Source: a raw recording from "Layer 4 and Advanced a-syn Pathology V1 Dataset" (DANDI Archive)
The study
Alpha-synuclein preformed fibrils, which seed Lewy-like aggregates, were injected into mouse primary visual cortex (V1), and neuronal calcium was imaged there in vivo months later, in layer 4 (3-6 months) and at an advanced stage (11-13 months).

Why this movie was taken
It is one recording of many, not chosen for what it shows, and may be uneventful. It is a run labelled DG (read as drifting gratings) in live Thy1-jRGECO1a mouse 1232, 13 months after injection; the file does not say whether it got fibrils or was a control. Two-photon imaging of jRGECO1a, a red calcium indicator in excitatory neurons, brighter when they fire; it does not label aggregates. Left: fluorescence, fixed contrast. Right: same field, dF/F against each pixel's 30th percentile in the clip, 0% (black) to +22% (white); fine speckle is noise, embossed edges are tissue motion. 150 frames, 0 to 59.6 s, about 0.4 s apart (10 Hz, 4 raw frames averaged), an excerpt from 1500 raw frames. Rigidly aligned (largest shift 5 px), smoothed in time and space; bleaching not corrected. Stimulus times not stored; scale not recorded; view may be rotated or mirrored.

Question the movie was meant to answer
Does fluorescence change during the visual stimulation run, and if so where, when, and in isolated spots or across the field?

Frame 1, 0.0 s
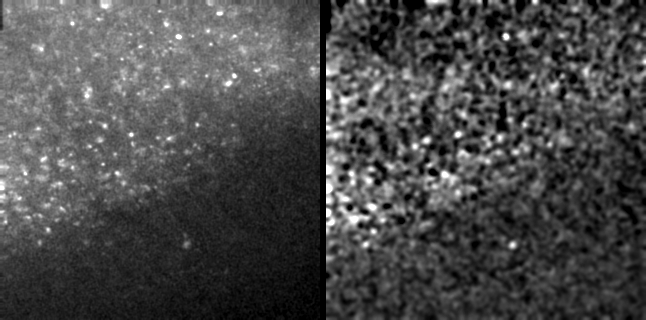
The tissue is mouse primary visual cortex, where excitatory neurons receive thalamic and local input. When a neuron spikes, voltage-gated channels admit calcium, jRGECO1a binds it and brightens, and pumps then clear the calcium; in V1 of Thy1-jRGECO1a mice the signal halves within about 110-180 ms of the last response peak [PMC6181368]. In healthy V1, drifting gratings drive sparse, orientation-tuned subsets of cells, with shared activity also appearing in the neuropil, the mesh of dendrites and axons between cell bodies [PMC5519560]. The experiment asks whether that pattern holds 13 months after injection. Templated alpha-synuclein aggregation could impair synapses and excitability, but this animal's treatment is unknown and aggregates are unlabelled.

At the start, the labelled tissue gives a diffuse neuropil glow studded with small bright puncta, and few outlines are clearly cell bodies. The puncta need not be active neurons: jRGECO1a is known to collect, unresponsive, in lysosomes [PMC4846379], and ageing cortex accumulates autofluorescent lipofuscin. A broad dim region borders this tissue, perhaps shadowed by a vessel or window edge or lying outside the well-focused plane; it is not evidence of neuronal silence or loss. The dF/F map is raised above baseline across much of the labelled tissue and, more evenly, in the dim region too, with adjacent bright and dark patches around puncta that suggest slight tissue displacement. A single frame cannot say whether this shared elevation is calcium, light or focus, and no set of cells stands out.

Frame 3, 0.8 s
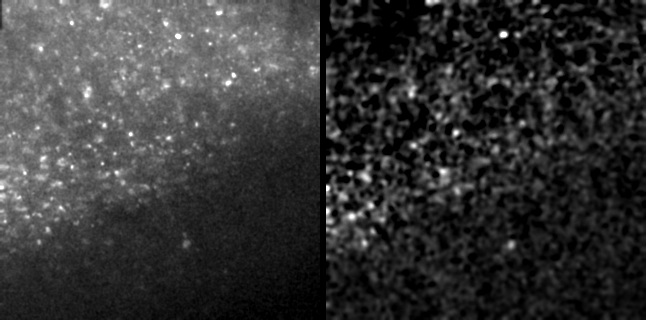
The neuropil signal falls across the field over these 0.8 s, by about 4% in the labelled tissue, without any clear set of neurons switching on. The dF/F map darkens broadly, mostly between 0.4 and 0.8 s, and even the dim region loses signal. Calcium clearing from dendrites and axons after earlier shared activity could cause this, as jRGECO1a is known to decay over a few hundred milliseconds, but so could slight focal movement or a drop in excitation light, stray light or detector output. The reach into poorly labelled tissue makes a purely neuronal cause less convincing.

Several puncta stay above baseline throughout, so they are not just frame-to-frame noise. Some keep dark neighbours, which fits displaced, steadily bright structures better than repeated firing. The isolated spot in the dim region has no obvious dark partner. It fades with its surroundings but keeps its lead of about 10% over them, so the fall belongs to the shared change and gives no sign of falling calcium in that structure. Without stimulus times, this cannot be called a visual response.

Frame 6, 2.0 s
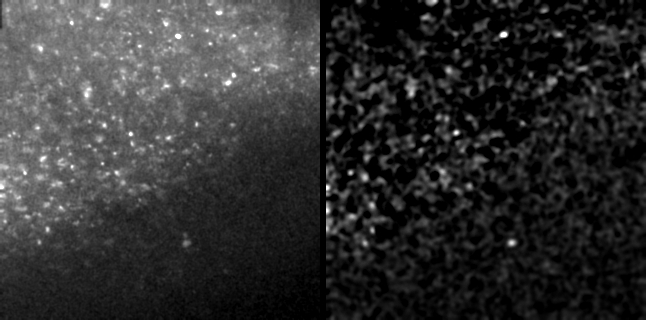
The neuropil settles at a lower signal rather than recovering, while one isolated structure goes the other way. Most of the further dF/F loss in the labelled tissue comes by 1.2 s, with little net change after that. Calcium pumped out after earlier shared activity could level off like this, but so could a small focal shift, so the cause stays open.

The isolated spot in the dim region dips slightly at 1.2 s, then brightens through 1.6 and 2.0 s as the neuropil stays low. This weakens the earlier idea that it simply follows its surroundings. A modest calcium rise in one neuron or process is possible, though a change in focus could also brighten it.

Several puncta nearer the labelled border dim, and one dark neighbour becomes more distinct, which fits slight tissue movement better than coordinated firing. No group of neurons turns on together, so there is still no recognisable grating response.

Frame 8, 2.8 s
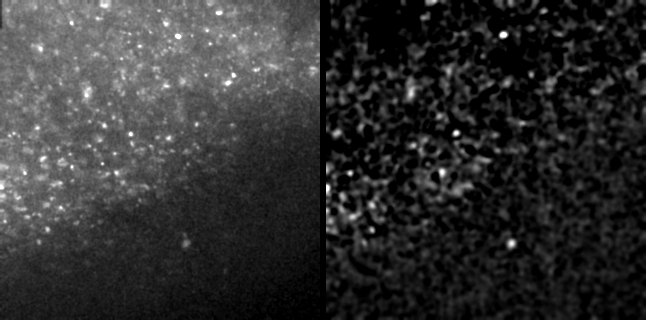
The neuropil remains near its lower level across most of the labelled tissue, but a small patch close to the dim border gains signal through 2.4 and 2.8 s. Calcium entering a local group of dendrites and axons could produce this diffuse, gradual rise. However, the brightest point in the patch is one of two neighbouring puncta that stay in place, while the dark patch beside it lies at the other, which is at or below its own baseline. One structure bright and its neighbour dim, with neither moving sideways, suits a slight difference in imaging depth better than firing. The patch is only modestly above the surrounding speckle and has no cell-body outline, so it is weak evidence for activity.

The isolated structure in the dim region keeps climbing, from about 15% at 2.0 s to 18% at 2.8 s. One brief spike-driven jRGECO1a transient would be expected to decline over this time, so the slow climb suggests either repeated firing or, just as plausibly, a gradual change in focus. Several persistent puncta also stay bright. No grating response involving a recognisable set of neurons has appeared.

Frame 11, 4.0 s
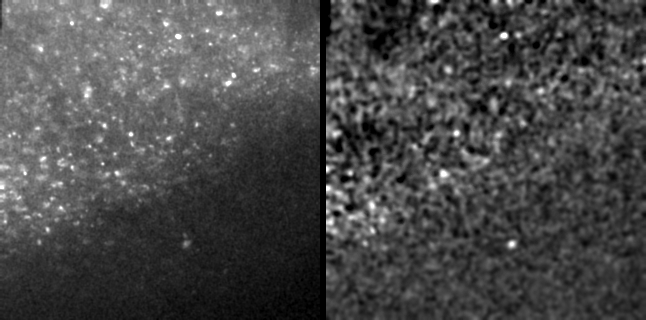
The field-wide signal now recovers, reversing the loss of the first second. The neuropil stays low to 3.2 s, then climbs through 3.6 and 4.0 s across all of the labelled tissue, by about 5%. The corner farthest from the dim border rises as much as the rest; it looks less bright in dF/F because much of it started below its own baseline, where the map is black. In V1, visual drive or arousal can load calcium into many dendrites and axons together, and a rise over about 0.8 s would suit that. But the poorly labelled dim region rises too, quite evenly and by about 11% of its small signal, so neuropil calcium alone is not a secure explanation. Out-of-focus fluorescence or stimulus-screen light reaching the detector could add signal there; a change in excitation fits less well, since it should scale every region by the same fraction.

The isolated structure in the dim region stays bright without a clear new transient. Near the border, the bright point persists while its dark neighbour fades, as a rising background would produce. No distinct set of neurons switches on, so a grating response remains unproven.

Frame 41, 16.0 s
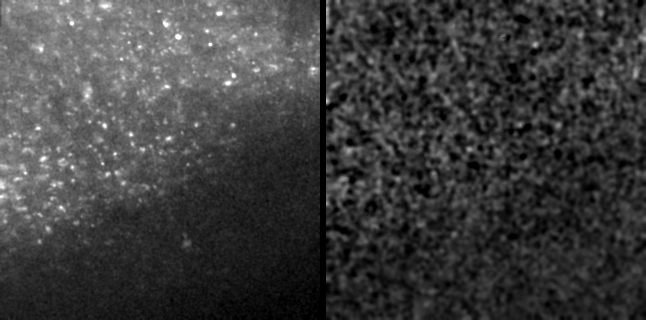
The rise at 4.0 s now proves to be one phase of a recurring field-wide rhythm: the signal peaks again near 7.6, 11.6 and 16.0 s, about every 4 s. In the last cycle it drops between 12.4 and 13.6 s, stays low until about 15.2 s, then climbs through 16.0 s. Such a cycle could be paced by the gratings, with neuropil calcium following each presentation. However, the poorly labelled dim region gains about 9-11% of its small signal at each peak against 3-5% in the labelled tissue, which is roughly three times brighter. The two therefore receive broadly similar absolute amounts of extra signal. That is what light added to the detector would do, probably from the screen; a change in laser power would scale both alike. The labelled tissue gains slightly more than the dim region, leaving room for about 1% of true neuropil calcium.

Beneath this rhythm, the isolated structure in the dim region loses its elevation from about 8 s and is near baseline by 14 s, apart from a brief return at 12 s. A bright punctum in the labelled tissue fades over the same seconds with the same return. Calcium may have fallen in each, but the joint, gradual loss fits tissue drifting in depth better than separate cells falling silent. No tuned set of neurons stands out in either phase.

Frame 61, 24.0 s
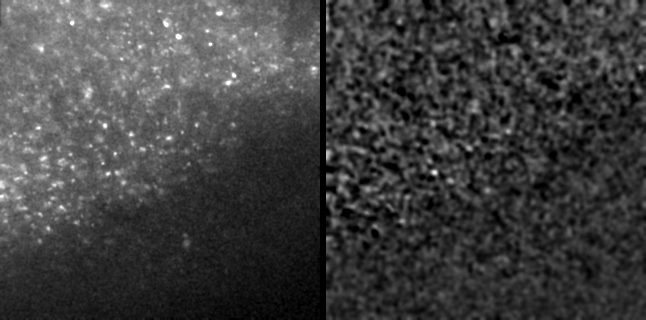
The shared signal is again in its rising phase at 24.0 s, with an overall level close to that at 16.0 s, so there is no sign of build-up or adaptation. Signal falls from 20.0 s to 20.8 s, stays low through 23.2 s, then recovers by 24.0 s. These times keep the 4 s spacing, and such steady timing suits external pacing better than spontaneous arousal. At 23.6 s the labelled and dim regions have each made a little over half of their rise, so neither clearly leads, although the noisier labelled tissue looks patchier in dF/F. The dim region gains almost as much absolute signal as the labelled tissue, which again points to added light, probably from the screen; a small neuropil calcium rise on the same schedule could be mixed in.

One compact spot near the dim border, weak at 16.0 s, strengthens from about 22 s, stays above baseline through the trough and is near its brightest at 24.0 s. It is the second of the two neighbouring puncta seen near the border in the first seconds: this one is now the brighter, while its partner, prominent at 2.8 s, has dimmed. Both keep their places, so a slow change in imaging depth is the simplest explanation. Sustained calcium in a small process is possible, but no responding cell body or tuned group emerges.

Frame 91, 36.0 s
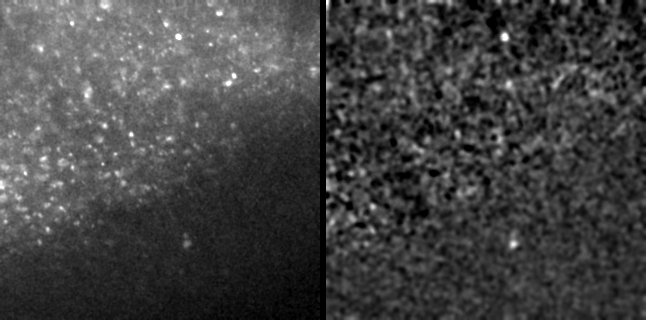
The imaged tissue leaves its earlier position in two steps, probably as the mouse moves. From about 28.8 s the puncta soften and their pattern changes; at 30.0 s the labelled tissue gains signal just when the shared cycle should be low, while the dim region sinks to about its lowest level by 30.8 s. Opposite changes in the two regions cannot come from shared light. Locomotion is known to raise V1 activity [PMC3661981], so real neuropil calcium could contribute, but the blurring makes a change of depth at least as likely.

The tissue then swings the other way. Puncta smear slightly at 33.2 s, and between 32.8 and 33.6 s one punctum and the isolated structure in the dim region brighten almost together, with a cluster near the labelled border rising alongside and peaking by 34.4 s. The compact spot of 24.0 s goes dark in dF/F. The resulting pattern of bright and dim puncta resembles that of the first seconds, as expected if the same plane came back into view; firing would not restore it. A broader, possibly cell-body-sized patch in the labelled tissue shares this timing, rising around 34.0 s and fading by 36.0 s, when the isolated structure has also begun to fall.

The 4 s rhythm continues underneath, with peaks at 28.0, 32.0 and 36.0 s. The puncta change began in its low phase, so it is separate from this cycle.

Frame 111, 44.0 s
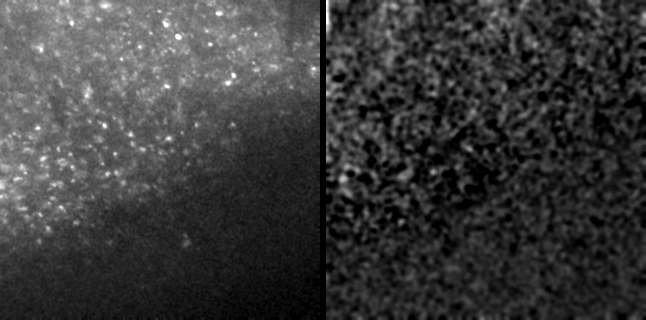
The tissue leaves the shifted state of 34-36 s, but not all at once. The isolated structure in the dim region is back near baseline by about 37.2 s, with only a weak return of about 5% at 38.4-39.6 s, whereas the brightest punctum stays elevated through 40.8 s and loses its dF/F signal by 41.6 s, though it remains visible in fluorescence. Small tissue movements in depth probably explain both, since a single spike-driven jRGECO1a transient should not outlast several seconds; structures lying at different depths would leave focus at different times. The staggered return still leaves room for separate calcium changes.

The 4 s cycle continues, falling from 40.0 to 40.8 s and recovering by 44.0 s. This time part of the labelled tissue begins regaining signal by about 42.0 s, while the dim region stays low until it lifts at 43.6 s. Shared light alone cannot explain that early rise, so slow calcium entry into neuropil is possible, but the concurrent puncta changes make focal drift equally plausible. No tuned group of cell bodies appears.

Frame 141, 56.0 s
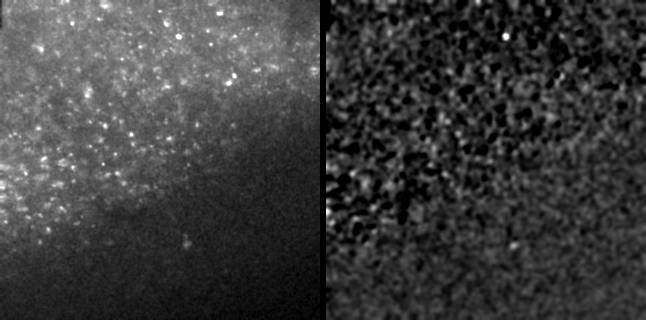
The tissue has moved again, and the movement is more plainly visible than at 33 s. Between 52.4 and 52.8 s the puncta smear along a shared direction, probably because the mouse shifted or ran. As this happens, one bright punctum and then, by 52.8 s, the isolated structure in the dim region rise in dF/F. Both remain elevated at 56.0 s, the isolated structure less strongly. The overall pattern of bright and dim puncta again resembles that at 35 s and in the first seconds, so the tissue seems to return to much the same plane. This supports the reading that movement brings steadily bright structures into focus. Movement-related firing could still contribute, but one spike-driven transient should have faded by now.

The shared cycle also persists, with peaks near 48, 52 and 56 s: signal falls through 53.6 s, stays low to 54.4 s, then returns from 55.2 to 56.0 s. At 55.6 s the labelled tissue looks patchy and low in dF/F mainly because the movement left it on a lower baseline; it has made about two-thirds of its rise, nearly as much as the dim region. Although locomotion often raises V1 activity, no sustained neuropil rise or tuned set of cell bodies follows the movement here.

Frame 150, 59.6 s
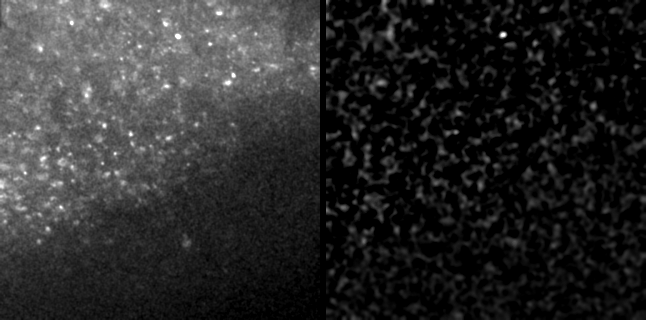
The shared signal completes another fall and begins to return, without a recognisable set of neurons firing. The field darkens between 56.0 and 57.6 s, stays low at 58.4 s, then rises modestly through 59.2 and 59.6 s, keeping the 4 s cycle. The labelled tissue recovers at least as early as the dim region, as near 42 s. Calcium entering the neuropil could contribute, but added light still best explains the even swings where labelling is poor.

The isolated structure loses most of its dF/F signal by 57.6 s. The bright punctum weakens at 56.4-56.8 s and then brightens again from 57.2 s, its dF/F peak slightly displaced, suggesting renewed tissue movement rather than sustained firing. Over the minute, the clearest changes are this periodic field-wide signal and movement-linked puncta. No compact, cell-sized spot flashes and decays as a strongly firing neuron would, though weak transients of 10-15% could be hidden in this noise. None of this demonstrates a grating response, nor can the lack of one be attributed to alpha-synuclein.

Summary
In V1, spiking excitatory neurons admit calcium, jRGECO1a brightens, and pumps restore the baseline. Gratings would be expected to drive tuned cells and shared neuropil activity, but here the labelled tissue showed mostly diffuse neuropil and bright puncta, with few recognisable cell bodies.

Two kinds of change dominated. First, the whole field fell and recovered every 4.0 s throughout, for example low by 2.0 s and recovering at 4.0 s, with later upswings at 16.0, 24.0, 44.0 and 56.0 s. The poorly labelled region gained about 9-15% per cycle and the labelled tissue about 2-5%, yet the absolute gains were broadly similar. This fits light added to the detector, probably from the screen, on top of at most a small neuropil calcium signal (about 1%).

Second, puncta entered lasting bright or dim states. The tissue drifted from its opening state after about 8 s, blurred and shifted further at 28.8-33 s, swung back towards the opening pattern at 33.6-36 s, and did so again after visible smearing at 52.4-52.8 s. The kymograph shows one such site, bright until about 8 s and again from 33.6 to about 36 s. Neighbouring puncta changed in opposite directions without moving sideways, so depth probably changed. No tuned neuronal group emerged.

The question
Partly. Fluorescence does change, both across the field and in isolated spots. The field-wide change recurs every 4 s, as the repeated kymograph bands and the low and high phases at 2.8 and 16.0 s show. The same beat is clear in three of four other runs labelled DG, including another from this mouse, but not in this mouse's spontaneous run a month earlier; it therefore probably follows the stimulus display. Following the display is not the same as a neuronal response: most of the signal behaves as an added offset, present where labelling is poor. Isolated changes occur in puncta and in the structure within the dim region, notably at 0-8, 33-36 and 52-56 s, and mostly fit movement.

No brief, cell-sized transients were found. The same search found dozens in the spontaneous run, in a different and brighter field. Transients below roughly 15-25% could be missed here, and absence could reflect focus, labelling or weak activity. With treatment unknown, nothing can be attributed to alpha-synuclein.

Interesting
1. The labelled tissue gains slightly more each cycle than the dim region (about 1% of its signal), including beside it at the same scan height, and also rises out of step with it at 30.0 and 42.0 s. Some neuropil calcium may be mixed with stray light and focal change. Confidence is low. Record stimulus times, then repeat with the screen shielded and with the excitation laser off; light leak would persist without excitation. Interleaving stimulus light with detection is an established remedy [PMC9041195].

2. Separate structures switch state together, hold for seconds and return to a pattern seen before (33.6-36 s, and after 52.4 s). The brain may settle at different depths as posture or locomotion changes; axial shifts of several microns are known to mimic activity in small V1 structures [PMC7318612]. Confidence is high for movement, low for its cause. Track running and compare with a z-stack or a calcium-independent fluorophore.

3. Many puncta stay visible throughout, despite changing dF/F. They may be lysosomes holding unresponsive indicator [PMC4846379], or lipofuscin, as autofluorescence rises with age in mouse cortex [PMC10067636]. Confidence is moderate that they are not simply firing, low on identity. Test with emission spectra, unlabelled age-matched mice and LAMP1 staining; phosphorylated alpha-synuclein staining would test any association with aggregates.

